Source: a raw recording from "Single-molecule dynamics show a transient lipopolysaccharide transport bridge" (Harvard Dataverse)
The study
The authors label one subunit of the machine (LptA, B, C, D or E), which carries LPS from the inner to the outer membrane, and film single molecules in bacteria (inferred to be live Escherichia coli). Some recordings test induced LptC variants or LpxC inhibition, each with controls.

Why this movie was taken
It is one of several control recordings, for comparing LptB motion with and without LptC(G153R), a mutant with disrupted binding to LptA. These cells carry the arabinose-inducible mutant but received no arabinose. Yellow to white is labelled LptB, the cytoplasmic ATPase of the inner-membrane complex (file name says 'jf dye'; tag and exact dye unknown). Blue is one inverted phase-contrast still of cell bodies, taken about 20 s earlier and repeated in every frame; it cannot show change and may be offset. TIRF lights only the side of each cell next to the coverslip. 150 frames, 0.10 s apart, 0 to 15.2 s, from the start of a 51 s recording; 30.7 µm square crop, 0.080 µm per pixel. No stimulus during filming. Smoothed, static background subtracted, fixed contrast with the brightest objects saturated; no bleach or drift correction. Spots can vanish by bleaching, blinking or leaving the lit zone; some may be dye stuck to glass. Brightness and spot counts are not comparable between movies.

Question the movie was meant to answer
How do labelled LptB molecules move, if at all, when the LptC mutant is not induced?

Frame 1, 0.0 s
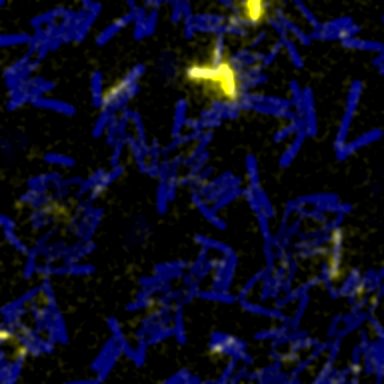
These rod-shaped bacteria, probably live E. coli, have a two-membrane envelope and must keep supplying LPS to the outer one. From other work, a pair of LptB ATPases on the cytoplasmic face powers LptF and LptG, which pull LPS out of the inner membrane and pass it to LptC. LptA then carries it across the periplasm to LptD and LptE in the outer membrane. LptB's motion should therefore report how its complex is anchored: complexes joined through LptA to the outer membrane should be nearly immobile, while unbridged ones should wander in the inner membrane. The G153R mutant tests that link by weakening the LptC–LptA contact. Here it is uninduced, so bridges should form normally, barring leaky expression.

At the start, labelled LptB is very uneven between cells. Most rods, many packed in clusters, carry only faint, patchy signal near background, with few clear spots. Several show intermediate signal along their length, while two touching rods and another at the field's edge are saturated throughout. Those are probably damaged cells that soaked up dye, or unusually high expressers, and single molecules cannot be resolved in them. One frame cannot separate anchored from mobile LptB; persistence of the discrete spots will be the test.

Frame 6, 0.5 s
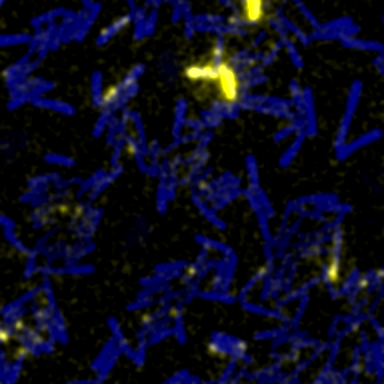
Some LptB molecules now hold still long enough to form resolvable spots, as expected if their complexes are tethered through LptA to the outer membrane. Spots on the rod above the saturated pair, beside the field-edge saturated cell, in the lower-left cluster and partway along the rod left of the pair keep their places from the first exposure. A spot at the edge of the central cluster appears by 0.1 s and stays within about a spot width through 0.5 s, though it dims; another in the cells below it holds from 0.3 s. A freely diffusing inner-membrane complex might move only a few tenths of a micrometre in that time, less than a spot's width, so this only leans toward anchoring, and dye stuck to glass could look the same.

Other LptB signal does not persist: faint patches change between exposures, and some spots last one frame. That could be unassembled LptB in the cytoplasm, unbridged complexes or blinking. In the intermediate rod on the right, signal spread along the length at first becomes concentrated near the lower end by 0.3 to 0.5 s, probably as LptB lights or lingers at one site there rather than by polar recruitment of the whole pool.

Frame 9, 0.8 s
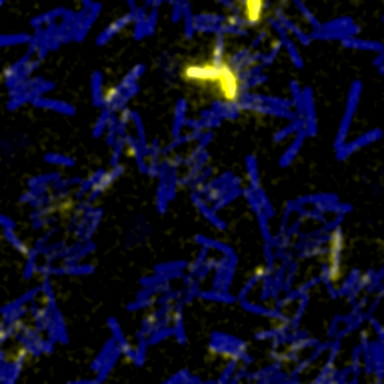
LptB seems to be in two states here: some molecules hold position while others shift within a few tenths of a second. A spot at the tip of a rod left of the right-hand cluster stays within about a spot width through all four exposures and brightens, and a pair in the lower cluster persists with shifts of at most a few tenths of a micrometre. That fits LptB in complexes tethered through LptA, though slow confined motion would look similar. A spot at the edge of a rod between the saturated pair and the left-hand cluster dims, then returns within about 0.3 µm; blinking in one slow complex could explain it.

Elsewhere, one rod gains signal that spreads along it by 0.7 s and forms a broad patch at 0.8 s, probably mobile LptB. The intermediate rod on the right loses its bright end after 0.6 s and is more evenly lit, so whatever LptB held there was bleached, dark or gone within a few exposures. The two weaker steady spots in the central and lower cells have faded, with bleaching, blinking or release all possible.

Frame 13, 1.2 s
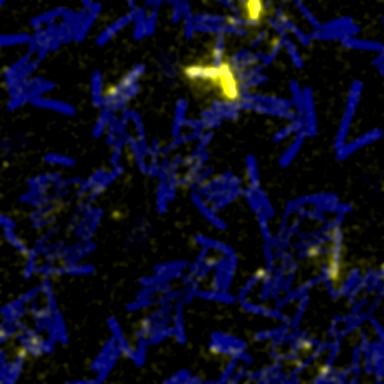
LptB still shows both behaviours, and the steady one now lasts longer. Partway along the rod left of the saturated pair, one spot has kept its place to about 0.1 µm since the first exposure, while fainter signal along that rod and its neighbour keeps rearranging. Spots above the saturated pair, beside the field-edge saturated cell and in the lower-left cluster are as steady. The spot at the rod tip left of the right-hand cluster persists too, but shifts by up to about 0.3 µm, so it may be diffusing slowly. A fixed spot beside changing signal fits LptB tethered through LptA, with mobile or unassembled LptB around it.

The broad patch I took for mobile LptB stretches along its rod, then thins almost to background, through spreading, bleaching or both. The intermediate rod on the right again becomes brightest at its lower end. Bleaching alone cannot explain that return; because the signal comes back at the same place, blinking or fresh LptB joining one site fits as well as redistribution. The lower-cluster pair no longer persists as two spots, so its anchoring is unproven.

A new spot at 1.1 and 1.2 s lies outside any cell outline and is probably dye on glass, so stillness alone does not prove tethering.

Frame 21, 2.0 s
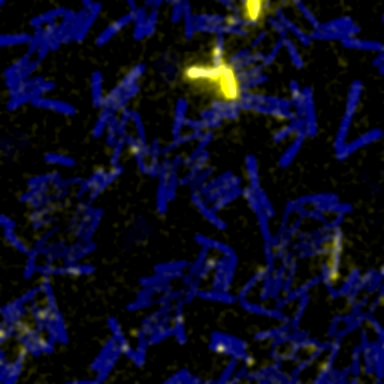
LptB loses one of its steadiest molecules without visible release. The molecule partway along the rod left of the saturated pair stays in place and bright through 1.5 s, then fades where it sits and is nearly gone by 1.9 s. At 1.7 to 1.8 s a second spot lies about a micrometre farther along the same rod, resolved in the same exposures, so this is a separate LptB rather than the first one sliding free. The fixed molecule therefore fits a complex held through LptA until it bleached or blinked off, giving a hold of at least 1.7 s.

Other LptB stays put. On the rod between the saturated pair and the left-hand cluster, signal shows again from 1.3 s and keeps within about a spot width to 2.0 s. The spots above the pair, beside the field-edge cell and in the lower-left cluster persist without interruption. Confinement over a spot width is weaker evidence: TonB, another inner-membrane protein reaching into the periplasm, roams a patch only about 0.27 µm in radius (PMC5147803). The rod-tip spot by the right-hand cluster dims almost in place, more like bleaching or blinking than escape. The probable dye on glass fades too.

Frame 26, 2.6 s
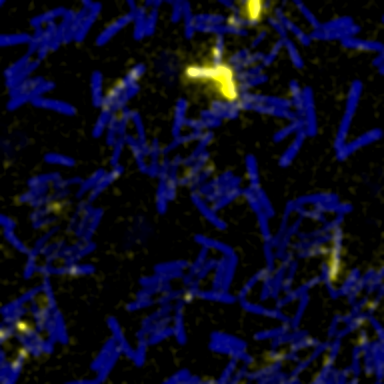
LptB at several sites settles into compact spots that hold for three or four exposures, while other LptB keeps moving. In the left-hand cluster, a diffuse patch at 2.1 to 2.2 s tightens by 2.3 s into a spot that stays put through 2.6 s. That could be a mobile complex becoming tethered through LptA, but a bright molecule replacing a bleached neighbour would look the same. A brighter spot in the lower-left cluster also holds from 2.3 s, and one on a rod just above that cluster shifts by about 0.3 µm before settling.

LptB signal rises along a rod left of the saturated pair and keeps rearranging, which suggests mobile molecules. In the intermediate rod on the right, the end spot peaks near 2.2 s, then spreads along the cell, more like redistribution than bleaching alone.

The spot between the saturated pair and the left-hand cluster shifts about 0.3 µm and fades by 2.3 s, perhaps slow membrane diffusion followed by bleaching. The one above the pair varies in brightness but stays in place in every exposure, so it remains one of the best anchored candidates.

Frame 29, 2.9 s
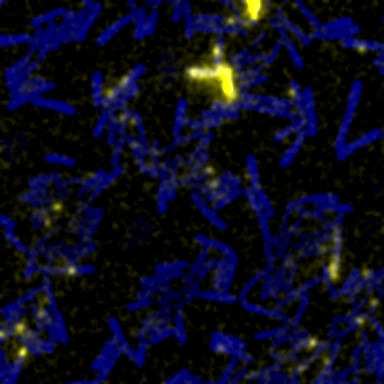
LptB's best tethering candidates are the three spots that have not moved since the first exposure: above the saturated pair, beside the field-edge saturated cell and in the lower-left cluster, each fixed to better than about 0.1 µm for 2.9 s. A complex free in the inner membrane would probably have wandered farther, although stuck dye would look the same. The molecule on the rod just above the lower-left cluster stays within about a spot width for roughly 0.8 s and brightens by 2.9 s, but creeps about 0.25 µm, so slow diffusion fits it too. Within the lower-left cluster, one bright LptB spot dims almost in place while its fixed neighbour brightens.

Other LptB seems mobile. Near the middle of the field, a drawn-out patch at 2.7 s is followed at 2.8 s by a compact spot nearly a micrometre away, but fainter signal remains behind, so two separate molecules could explain it. The rod left of the saturated pair also keeps rearranging. In the intermediate rod on the right, LptB is again concentrated at the lower end.

The left-hand cluster spot loosens before tightening again, weakening my capture reading.

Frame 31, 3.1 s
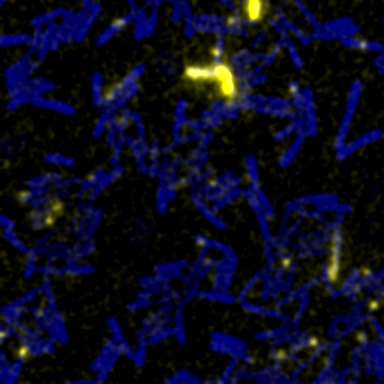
LptB on the rod just above the lower-left cluster is lost after a slow creep. It dims at 3.0 s and is barely visible by 3.1 s, a further 0.2 to 0.3 µm along, and over the last second it has crept roughly half a micrometre in all. That is more than a firmly bridged complex should move, so slow membrane diffusion ended by bleaching, blinking or leaving the lit zone now fits better than tethering. The brightest LptB in the lower-left cluster keeps its position, as it has since the first exposure, and a spot in the lower-right cells holds over this interval, consistent with anchoring.

Mobility remains harder to trace. In the left-hand cluster, one compact LptB spot holds to 3.0 s and then spreads, while its neighbour stays put and brightens. This may be a loosely held complex beside a tethered one, though overlapping molecules could do the same. Near the middle of the field, the compact spot persists but dims in place while its companion vanishes by 3.0 s. In the intermediate rod on the right, signal rises along the cell while the lower end stays bright, which fits a mobile pool around a lasting site.

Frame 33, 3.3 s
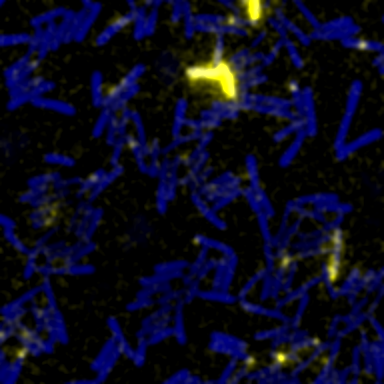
LptB tethering looks brief or hard to follow at several sites, while a few molecules keep still. In the left-hand cluster, the neighbour I called tethered stays compact at 3.2 s but spreads into a dim patch by 3.3 s. That weakens the reading: it may be a loosely held complex, or several overlapping mobile ones. On the rod above the saturated pair, the compact spot varies in brightness, partly against glow from the pair, but its centre does not shift, so nothing here shows it sliding.

The best new anchored candidate is LptB at the upper-right rod, steady to about 0.1 µm. LptB at a rod tip in the group right of the saturated pair stays bright but has crept about 0.4 µm along its rod since 2.9 s, which fits slow membrane diffusion. One lower-right molecule brightens almost in place. Another near the right edge holds to 3.2 s, then vanishes without visible travel, favouring bleaching or blinking. The bright upper spot of the lower-left cluster is gone, while the fixed one beside it dims but stays.

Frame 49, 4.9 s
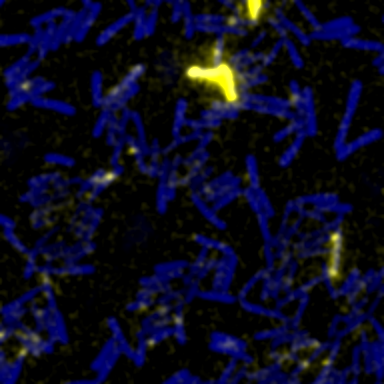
LptB's longest-held sites have now lasted nearly 5 s. In the lower-left cluster one spot has stayed fixed in every exposure, brightening and dimming without moving, and the spots above the saturated pair and beside the field-edge saturated cell are equally still. A bridge through LptA could hold a complex that long, though a stuck molecule or successive molecules at one site could too. The lower-right molecule stays within a few tenths of a micrometre until 4.1 s, then is lost by about 4.5 s.

The upper-right spot holds to about 0.1 µm, then vanishes abruptly after 3.6 s, favouring bleaching or blinking. The rod-tip spot creeps on along its rod, about 0.6 µm in all, and fades by 3.8 s, so it was probably never tethered.

On the rod between the left-hand cluster and the saturated pair, an LptB spot keeps to one area until 4.4 s, then moves about 0.7 µm along the cell by 4.9 s, visible in each exposure on the way. That is slow membrane diffusion, or a complex released from a bridge. In the intermediate rod, LptB lights abruptly at one point near the upper end at 4.5 to 4.6 s while the lower end stays bright though dimmer; a molecule arriving or lighting at a second site fits as well as redistribution.

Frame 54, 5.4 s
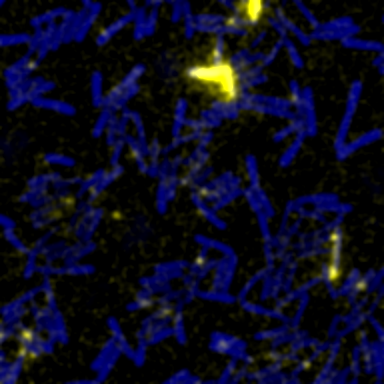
LptB again splits into still and redistributing molecules. In the central cluster, one appears by 5.0 s and stays within about a spot width through 5.4 s, as does another beside the lower end of the intermediate rod; both fit complexes bridged through LptA, or slow diffusion over so short a time. A spot outside any cell outline, probably dye on glass, is stiller than either, fixed to about 0.04 µm.

On the rod just above the left-hand cluster, LptB is drawn out at 4.9 s, then brightest about 1 µm along the cell by 5.0 s, where it dims. A membrane complex would rarely travel that far in one exposure, so one molecule fading beside another fits better. In the lower-left cluster, the fixed spot keeps its place while a second lights about a micrometre away, so the shifting signal there comes from neighbouring molecules rather than from the anchored site.

The saturated pair abruptly loses signal at its free ends by 5.2 s. Gradual bleaching seems unlikely; those ends may have lifted from the TIRF zone, though saturation hides the cause.

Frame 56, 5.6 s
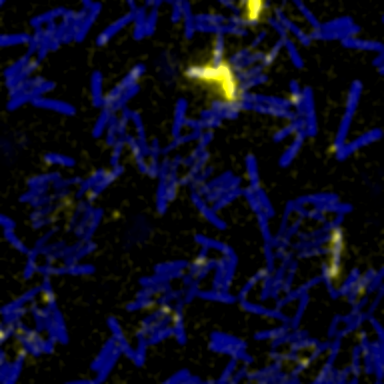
LptB's clearest single-molecule ending comes now: the spot beside the field-edge saturated cell, fixed and steady in brightness since the first exposure, drops to background between 5.4 and 5.5 s in one step. A single step without travel is what one bleaching dye gives, so this was probably one molecule held for at least 5.4 s, by an LptA bridge or by sticking to glass.

Two briefer candidates lose contrast without travelling far. The molecule in the central cluster keeps its place but broadens by 5.6 s, and the one beside the intermediate rod's lower end is bright to 5.5 s, then dims. Another LptB, in the cells just below the middle of the field, persists with shifts of about 0.2 µm.

LptB also brightens almost in place near the top of the lower-left cluster and on a rod right of the saturated pair, but too briefly to call tethered. In the intermediate rod, the brightest end switches from lower to upper at 5.5 s, each at its own fixed point, then signal evens out; independent blinking at two sites explains this as well as redistribution.

The saturated pair stays dimmer, and the left rod's free end remains visible. That weakens my abrupt-lifting idea; bleaching or gradual tilting now fits too.

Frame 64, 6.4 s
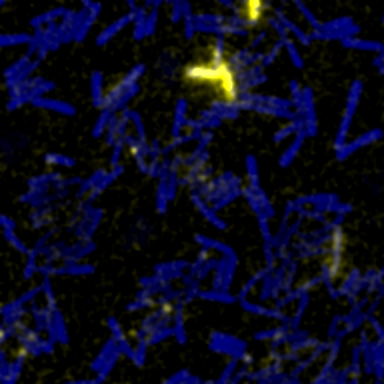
Separate LptB molecules, some slowly mobile, explain most changes in this interval. In the rod left of the saturated pair, one spot stays near the upper end while another lights near the lower end at 5.9 to 6.0 s; both show in the same exposures, so this is two molecules blinking or moving independently rather than one pool crossing the cell. In the intermediate rod, the upper-end spot relights in place at 5.9 to 6.0 s and is lost by 6.2 s, leaving dimmer, more even signal at 6.4 s, as bleaching or blinking at a fixed site would.

On the rod just above the left-hand cluster, LptB sits near one end to 5.9 s, then a spot appears about 1.5 µm away at 6.0 s. That is too fast for a membrane complex, so separate molecules or cytoplasmic LptB are likelier.

LptB beside the V-shaped rods creeps about 0.3 µm by 6.0 s and then dims, which fits slow membrane diffusion better than a firm bridge. The spots above the saturated pair and in the lower-left cluster stay fixed. The probable dye on glass disappears in one step after 6.1 s without moving, so that behaviour does not prove a bridge.

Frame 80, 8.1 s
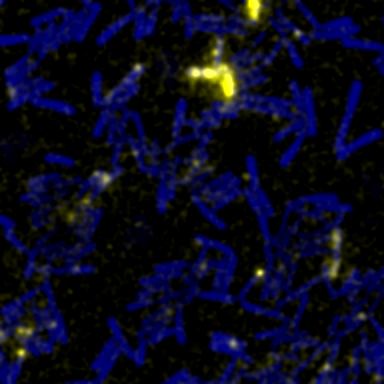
LptB again divides into slowly mobile molecules and a few lasting sites. In the rod left of the saturated pair, one spot creeps toward the lower end from 6.7 to 7.1 s; another is at the upper tip by 8.1 s, with no path joining them, so they are probably different molecules. The intermediate rod brightens only modestly at its lower end, so most of the dimming seen by 6.4 s persists. LptB also accumulates on the rod just above the left-hand cluster, first at one end, then in a broad patch.

Between that rod and the middle of the field, one LptB spot holds until about 7.1 s, dims and shifts, then brightens within about 0.3 µm at 7.4 to 8.1 s. That fits a slow or loosely held, blinking complex, though replacement would too. The fixed spot in the lower-left cluster stays lit and in place throughout, as does the one above the saturated pair; both fit tethered complexes, or stuck dye. A bright spot at the curved rod's tip is too new to judge.

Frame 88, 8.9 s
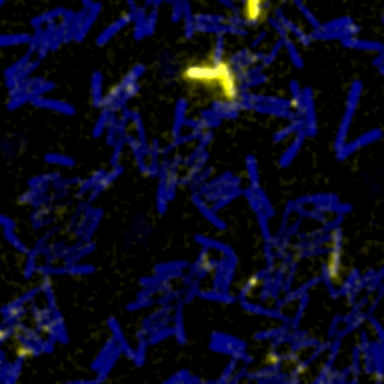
LptB loses another long-held molecule: the spot on the rod above the saturated pair, fixed in every exposure since the start, falls to background within two exposures after 8.6 s without moving. That abrupt loss favours bleaching over release, so LptB was held there for at least 8.6 s, either in a bridged complex or by sticking. The lower-left cluster's fixed spot remains, though signals just above it come and go.

Slow, confined molecules persist beside these. The best-followed one, on a rod right of the field-edge saturated cell, stays detectable through 8.8 s. Around 8.6 s its position shifts by roughly 0.5 µm, and it is nearly lost by 8.9 s. That creep is more than a firmly bridged complex should show, so this is probably slow membrane diffusion or two successive molecules.

The bright LptB at the curved rod's tip dims and is lost by 8.4 s. A spot then appears roughly 0.8 µm along that rod at 8.8 to 8.9 s; a freed complex could cover that distance, but the dark gap leaves a second molecule equally likely.

LptB on the rod just above the left-hand cluster thins out, and in the intermediate rod it is brightest at the lower end by 8.6 s.

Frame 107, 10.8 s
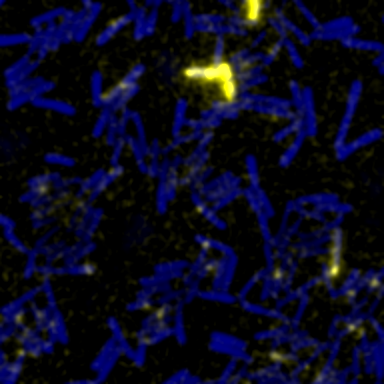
LptB gives its clearest view of a single mobile molecule here. On a rod right of the saturated pair, a compact spot moves about 0.7 µm along the cell from 10.2 to 10.7 s, visible in each exposure, as an unbridged complex in the inner membrane should. It is not a firm anchor, although it stays compact while moving, so it is far slower than free cytoplasmic protein.

Other LptB is still. At the junction of the V-shaped rods, one molecule holds to about 0.1 µm from 9.8 to 10.5 s and is lost by 10.8 s. Another at a rod end in the left-hand cells keeps within a spot width from 10.2 to 10.8 s, and the fixed spot in the lower-left cluster persists. These fit complexes bridged through LptA. In the left-hand cluster, an LptB spot shifts about half a micrometre over the same period, more like slow membrane diffusion.

The second spot on the curved rod is lost by 9.2 s, so release there remains unproven. LptB in the intermediate rod evens out, then is brightest at the lower tip by 10.2 s. The saturated pair's left rod dims into separate maxima, probably as bleaching exposes uneven LptB, though tilting could contribute.

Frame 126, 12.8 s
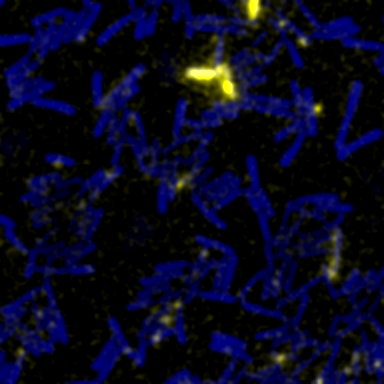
LptB now gives a strong new tethering candidate at the upper right, on the rod near the field-edge saturated cell: one spot holds to about 0.1 µm from 11.4 to 12.8 s with only one dark exposure, consistent with a bridged, blinking complex. The fixed spot in the lower-left cluster also persists. In the lower-right cells, one spot stays within about a spot width from 11.1 to 12.4 s, but drifts by roughly 0.3 µm, so slow or confined diffusion fits it as well as a bridge. The molecule at the rod end in the left-hand cells goes dark by 11.5 s, and signal returns within about 0.3 µm from 11.8 to 12.1 s, through blinking or replacement.

In the central cluster, LptB stays compact at 12.1 to 12.4 s, then draws out by 12.8 s, perhaps slipping free or overlapping a neighbour. A bright newcomer just outside a rod is stiller than any of these, fixed to about 0.04 µm, and is probably dye on glass.

LptB in the intermediate rod evens out by 12.4 s. Within the saturated pair, maxima merge and separate and the junction dims, so bleaching over fixed, uneven LptB no longer suffices; redistribution or tilting probably contributes.

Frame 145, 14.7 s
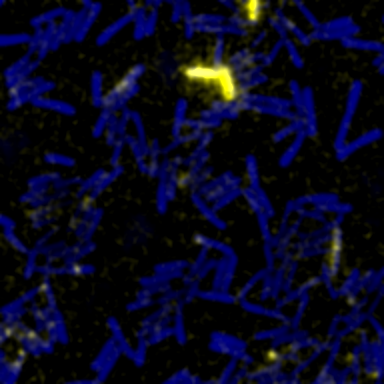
LptB at the upper-right rod remains one of the clearest tethering candidates: it stays within about 0.1 µm through 13.9 s, then is lost without travel, after some 2.5 s at one place. The fixed spot in the lower-left cluster is still present. A fainter molecule at a rod tip in the group right of the saturated pair holds equally tightly from 13.4 to 14.4 s, dimming repeatedly, then is lost. Complexes bridged through LptA should behave this way, with blinking and bleaching. LptB near the end of the bent rod below the middle of the field disappears after 13.5 s and returns within about half a micrometre at 14.2 s, which replacement would also explain. The probable dye outside the rod vanishes by 13.4 s without moving.

In the lower-right cells, LptB spots recur over roughly a micrometre, favouring several molecules or a mobile complex over one anchor. The intermediate rod's LptB keeps shifting between lower-end, whole-length and mid-cell signal.

The saturated pair regains signal along the left rod and at the junction by 14.7 s, so my bleaching account of its maxima is inadequate; redistribution or tilting fits better. The central cluster's LptB is compact again at 12.9 to 13.0 s, about half a micrometre from its earlier place, then fades, which fits slow diffusion.

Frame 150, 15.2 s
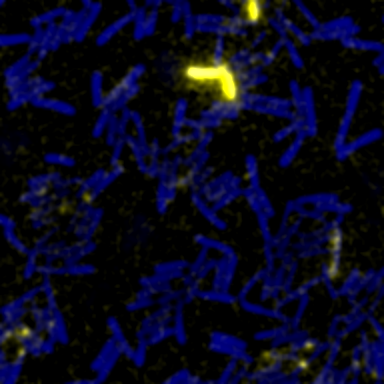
LptB ends the recording as it began, with a few fixed molecules among slowly moving ones. The spot in the lower-left cluster is still where it was in the first exposure, so LptB, or dye, has been held there for 15 s. Among the lower-right cells, one LptB stays within a spot width to 15.0 s, dimming at 14.8 s, but slides about 0.3 µm before weakening by 15.1 s, which fits slow membrane diffusion; two neighbours hold for the last three or four exposures, too briefly to judge. LptB at the bent rod's end shifts about half a micrometre along the rod between 14.7 and 14.8 s and is lost by 14.9 s, as an unbridged complex might, although a second molecule is possible.

In the central cluster, LptB alternates between a compact spot and a patch about a micrometre long, suggesting mobile or overlapping molecules. The intermediate rod still shifts signal between its middle and ends. The saturated pair's junction dims at 14.8 s and recovers by 14.9 s, too reversible for bleaching.

Without mutant induction, LptB therefore shows mixed behaviour, mostly slow wandering with a few fixed sites; tethering is plausible but unproven, and G153R's effect needs the induced recordings.

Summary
LptB is the cytoplasmic ATPase that powers LPS extraction by LptF and LptG. LPS then passes through LptC and LptA to LptD and LptE. A complex bridged through LptA should move little, while an unbridged one should wander in the inner membrane.

LptB showed mixed behaviour throughout. A few spots were fixed to about 0.1 µm or better: in the lower-left cluster (0 to 15.2 s), on the rod above the saturated pair (0 to 8.6 s), beside the field-edge saturated cell (0 to 5.4 s), partway along the rod left of the pair (0 to 1.8 s) and at the upper right (11.4 to 13.9 s). Those above the pair and beside the field-edge cell ended abruptly without moving, favouring bleaching over release. Most other LptB that could be followed crept: about half a micrometre on the rod above the lower-left cluster by 3.1 s, and about 0.7 µm along rods at 4.4 to 4.9 s and 10.2 to 10.7 s. In the intermediate rod, signal favoured the lower end at 2.6 s, both ends at 4.9 s and the lower end again at 8.9 s, then was patchy along the cell at 15.2 s. No sustained change in mobility appeared.

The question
The movie answers this largely, but not why. Without mutant induction, most LptB spots that last at least 0.7 s wander by about 0.2 µm, with displacements that suggest a diffusion coefficient near 0.05 to 0.1 µm² per second; this is rough, because linking was limited to half-micrometre steps. About one track in ten stays within 0.1 µm, for up to several seconds, and a second uninduced recording gave a similar fraction. Stillness fits bridging through LptA, but spots outside any cell were as still or stiller, and slow wandering can stay within a spot width for half a second, so brief holds prove little. Fast-moving LptB would blur and be missed, crowded cells obscure identity, and bleaching hides how long bridges last. Bound fractions remain unknown, and this control alone cannot show what LptC(G153R) does.

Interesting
1. One LptB site in the lower-left cluster stays lit and unmoved for all 15 s, with brightness rising and falling. It could be a lasting transport site holding several molecules or exchanging them, or simply stuck dye. Confidence in the stillness is high, in its cause low. Co-imaging LptD, with tag-free dye controls, would test this.

2. In the intermediate rod, LptB brightens and dims mainly at two fixed points near the ends. That argues against bleaching alone, but the ends hardly trade signal, so blinking or exchange at local sites is as likely as a pool moving along the cell. Confidence is low for the cause. Photoactivating one end, with fixed cells as controls, would test movement; varying LptF and LptG levels would test assembly.

3. A few cells carry far more label than their neighbours throughout. They may have damaged envelopes that admit dye, or express more LptB. I am confident of the difference but not its cause. A viability stain, tag-free cells and an independent LptB measurement would separate these; excess LptB could enlarge the unassembled pool.

